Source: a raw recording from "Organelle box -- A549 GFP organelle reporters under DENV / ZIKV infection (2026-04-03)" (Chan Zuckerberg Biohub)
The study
Live A549 human lung adenocarcinoma cells, each well carrying one GFP-tagged organelle marker, were imaged in 3D every 6 h on a spinning-disk confocal in two uninfected control wells, a dengue-infected well and a Zika-infected well.

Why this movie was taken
It is one of 8 fields of the dengue well (C1) for the LAMP1 marker; 9 Zika fields (D1) and 18 uninfected fields (A1, B1) share its layout, scale and fixed contrast. The collection allows an organelle to be compared across conditions over time; this field was not chosen for what it shows. Left panel: GFP-tagged LAMP1, a marker for lysosomes, as a maximum projection that may not span the whole cell depth (gamma 0.7; the brightest parts can saturate). Right panel: label-free phase of the same field, one plane, reconstructed from brightfield. Only 4 frames, at 0, 6, 12 and 18 h after the first; filming began a few hours after virus was added, dose not given. 0.352 µm per pixel. No channel reports which cells are infected. Cells can move, divide or detach unseen between frames. Bleaching, drift and focus are uncorrected, and fields of one well may overlap.

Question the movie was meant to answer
Do the amount, distribution or appearance of the LAMP1 signal, and the shape and number of the cells, change over 18 h in a dengue-infected well, and does any change differ from that in the control wells?

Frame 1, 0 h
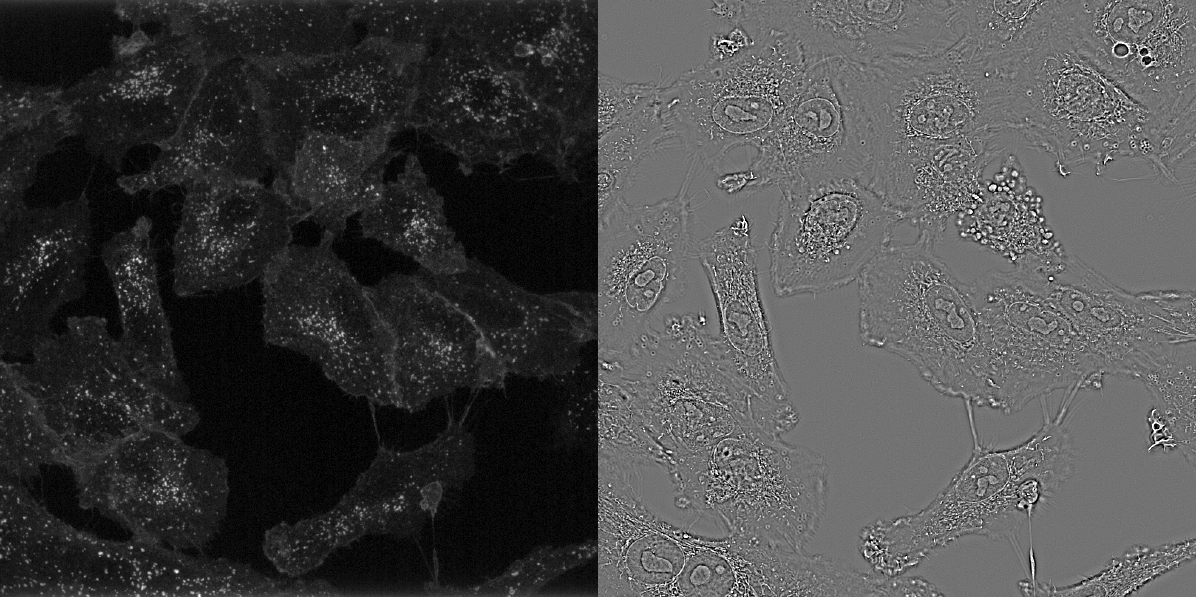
These A549 lung carcinoma cells carry GFP-tagged LAMP1, a heavily glycosylated membrane protein of late endosomes and lysosomes, the acidic compartments that degrade endocytosed and autophagic cargo. Motors carry lysosomes both ways along microtubules, inward to the centrosome by dynein and outward by kinesins, so their spacing reflects traffic and nutrient state. In other work, dengue virus enters by endocytosis, fuses in acidified endosomes and replicates on remodelled ER, while altering autophagy. The experiment asks whether that load changes lysosome number, size or position, or the cells' survival.

At this point most cells look healthy: they lie flat and spread in a subconfluent sheet, with smooth nuclei and distinct nucleoli, and thin strands tether some across open gaps. Their lysosomes are small, separate puncta, densest beside the nucleus, probably near the centrosome, with others scattered toward the periphery. A fainter LAMP1 haze and brighter cell borders suggest that some protein sits at the plasma membrane, as expected when it is expressed from a tag. One cell near the upper right already holds swollen endolysosomes: LAMP1 rims the round vacuoles beside its nucleus, about 4 to 5 µm across, far larger than the puncta. Another cell is studded with dense round bodies, mostly near its margin, with no bright LAMP1 rims; they are probably surface blebs of a contracted cell, though lipid droplets remain possible. Infection cannot be assigned to either cell, or any other.

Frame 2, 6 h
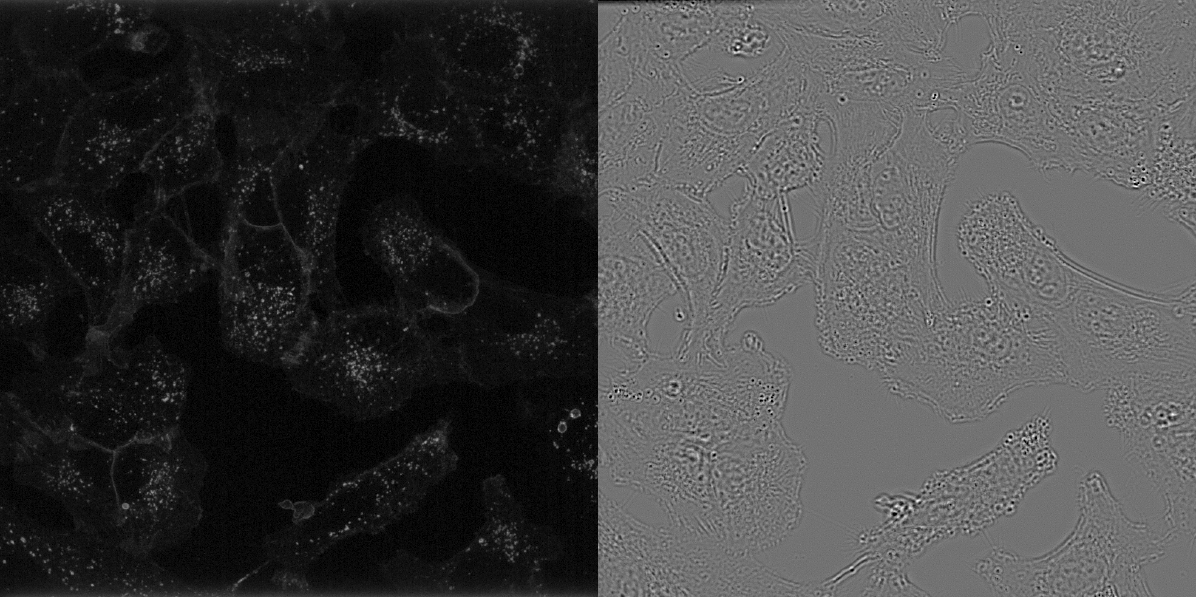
The cells have rearranged by crawling and changing their contacts over these six hours, with no sign of mass rounding or detachment. Gaps in the sheet have new outlines, several cells have new shapes, and a spread cell now occupies formerly bare ground near the lower edge. Six hours is too long to trace every cell: the one studded with dense round bodies can no longer be identified, so its fate is unknown.

The lysosomes remain mostly small, separate puncta clustered beside nuclei, so no general swelling or dispersal is visible. The diffuse LAMP1 haze has dimmed, with the typical signal over cells falling by about half, leaving thin lines at cell contacts more distinct. Loss of LAMP1 is unlikely to be the cause: nuclear detail in phase softens too, and two other fields of this well keep their signal at 6 h, so this field was most likely caught at a different focal depth. A few larger LAMP1 rings, 3 to 4 µm across, lie among refractile bodies in a cell at the right edge that also holds ordinary puncta, so they are probably swollen endolysosomes. A similar ring lies at the upper right, where a vacuolated cell sat at 0 h. None of this can be attributed to dengue.

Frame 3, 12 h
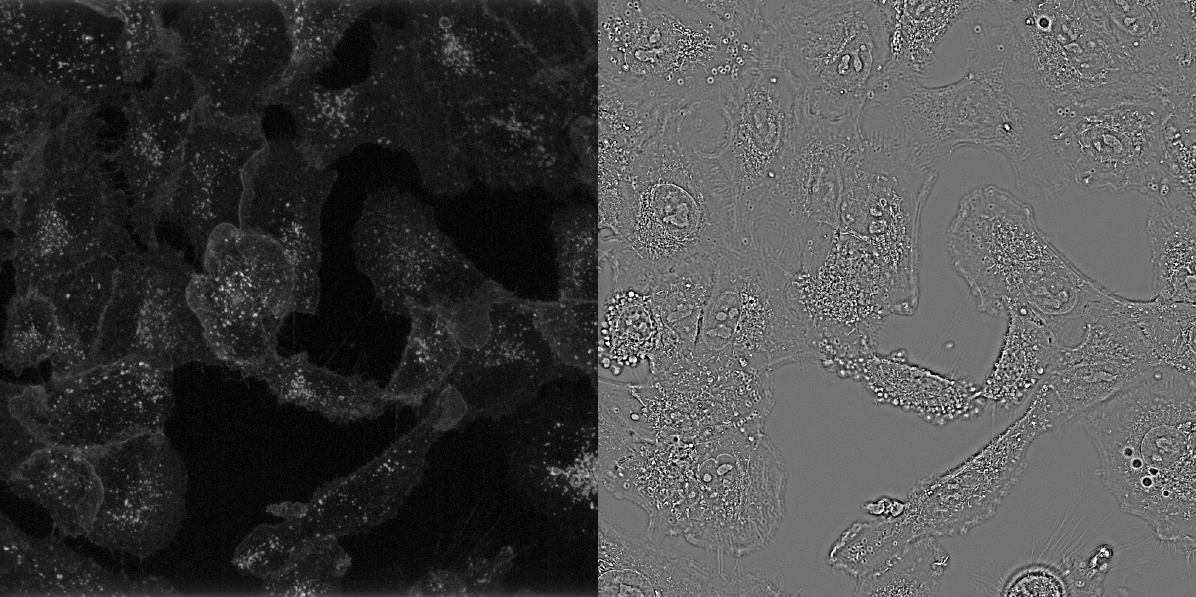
The sheet keeps rearranging, and some cells now climb over or pull away from one another. Near the centre, a compact granular cell with ruffled, LAMP1-bright edges overlaps a flatter neighbour. Stacked membranes probably add to its brightness, so it need not hold more lysosomes. Elsewhere, fine strands span narrow clefts between cells, probably retraction fibres or remaining adhesions. Several cells look more granular; a compact cell at the left edge and narrow cells below the centre are fringed with round beads, probably blebs of contracted cells. One cell at the lower edge is rounded, with fine fibres radiating from it: either mitotic rounding or loss of adhesion could do this (PMC10165398), and neither indicates dengue by itself.

The LAMP1 haze has returned along with sharp nucleoli and fine basal fibres, as expected if focal depth, not protein loss, dimmed it at 6 h. Lysosomes remain mostly punctate and perinuclear, with no sheet-wide swelling or dispersal. One spread cell at the right has about five round vacuole-like bodies beside its nucleus. Strong LAMP1 coincides with one, probably a swollen endolysosome; the others have little or no LAMP1 rim, so their identity is open. Near the upper right, another cell holds a single LAMP1-ringed vacuole about 4 µm across. Nothing here can be assigned to infection, because infected cells are unmarked.

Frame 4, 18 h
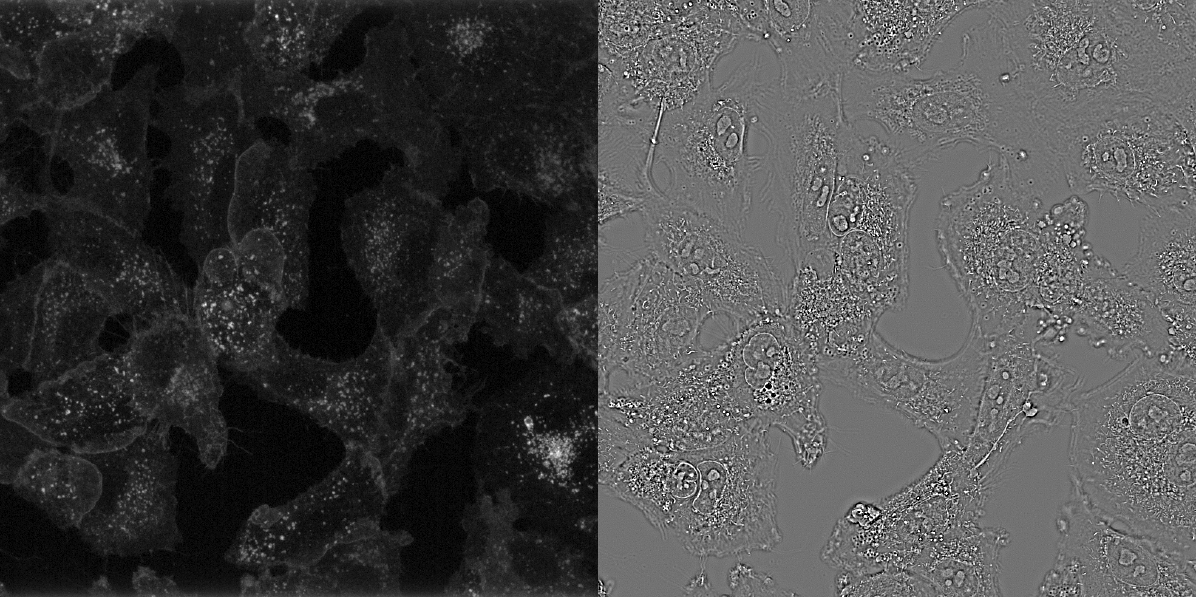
The cells are still moving and spreading, and there is no sheet-wide collapse that would suggest widespread virus-induced death by now. Near the centre, a cell that was narrow and ruffled at 12 h appears to have flattened into a smooth, concave-edged bridge between its neighbours, probably under actomyosin tension between adhesions. The compact, LAMP1-bright cell beside it still overlaps its neighbour, now under rounded lobes. Where the rounded cell lay at the lower edge the ground is bare, with spread cells on either side; it may have divided and respread, moved or detached, and the six-hour gap hides which.

Most lysosomes remain discrete and perinuclear. The large right-hand cell, probably the vacuolated one from 12 h, keeps a dense juxtanuclear cluster, consistent with net dynein-driven transport; some uninfected cells of this line have equally bright clusters, so it is not a sign of infection. Only one of its roughly five vacuole-like bodies is still distinct, and a LAMP1 ring coincides with it, which supports a swollen endolysosome. The others may have shrunk, fused or left the focal plane. Another cell at the left has dark perinuclear bodies without clear LAMP1 rims, and blebs or fragments line an edge at the right. These remain local changes, not attributable to dengue.

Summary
Lysosomes receive endocytic and autophagic cargo. Opposing microtubule motors place them in the cell, and LAMP1 coats their limiting membrane. At 0 h the A549 cells form a spread, subconfluent sheet with discrete puncta, mostly near the nucleus. Some tagged LAMP1 probably lies on the plasma membrane, and one cell already holds LAMP1-rimmed vacuoles 4 to 5 µm across.

By 6 h the cells have rearranged but keep perinuclear lysosomes. Their LAMP1 haze falls by about half while phase detail softens, then returns at 12 h; other fields of the well do not dip, so focal depth is the likely cause. At 12 h cells overlap, some are granular or beaded, one is rounded, and one holds about five vacuole-like bodies, one with strong LAMP1. By 18 h cells are still spread and cover more of the field, as expected from migration, spreading or growth. The probable continuation of the vacuolated cell has a dense juxtanuclear LAMP1 cluster and one LAMP1-ringed body. Lysosomes elsewhere remain punctate, so degradative compartments keep their general organization, although acidity and function were not measured.

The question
Partly. From 0 to 18 h most lysosomes stay small and perinuclear, with no sheet-wide swelling or dispersal. Mean LAMP1 over cells falls about 7% and puncta density about 25%; the 6 h values are unusable because of focus. Cells change shape, position and overlap, with no mass rounding. Cell cover rises from about 76% to 86%, and nuclei counted by eye from about 21 to nearly 30, with uncertainty from overlap and the field edge. Deaths between frames could be missed.

Three uninfected fields from both control wells change similarly: mean LAMP1 falls 3 to 22%, puncta density 9 to 32%, and cover rises to 79 to 95%. Two other dengue fields fall within or near these ranges. No dengue-specific change stands out, but this is a handful of fields, infected cells are unmarked, and infection had begun hours before 0 h, so an effect confined to some cells cannot be excluded.

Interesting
1. LAMP1 rings 3 to 5 µm across surround or lie on vacuole-like bodies in a cell at the upper right at 0 h and near there at 6 and 12 h, and in a cell at the right edge from 6 to 18 h. They are probably swollen endolysosomes, from impaired PIKfyve activity (which enlarges lysosomes in other work, PMC11171791) or lysosomal stress. Confidence is fairly high for LAMP1-bounded vacuoles, low for identity across frames and for cause. Another dengue field has one, but one uninfected cell also holds many enlarged, ring-like LAMP1 vesicles at its first frame, so swelling is not specific to infection. Test with minute-scale imaging, pH and dextran probes, and dengue NS3 staining.

2. Not every round body is an endolysosome. Dense bodies along the margin of one cell at 0 h and of others at 12 h are probably blebs, and a contracted uninfected cell has similar ones. Dark bodies beside a left-hand nucleus at 18 h, and most of those in the right-hand cell at 12 h, lack clear LAMP1 rims and could be lipid droplets, which dengue depletes through lipophagy in other work (PMC3185800), or other vacuoles. Confidence is moderate. Test with BODIPY, LAMP1, membrane and viral staining in infected and control wells.

3. A granular, LAMP1-edged cell overlaps central neighbours at 12 h, and rounded lobes overlap there at 18 h. This may reflect weak contact inhibition or early extrusion. Overlap is likely; cause is unknown. Test with membrane-labelled mosaics, z-stacks and a death reporter.

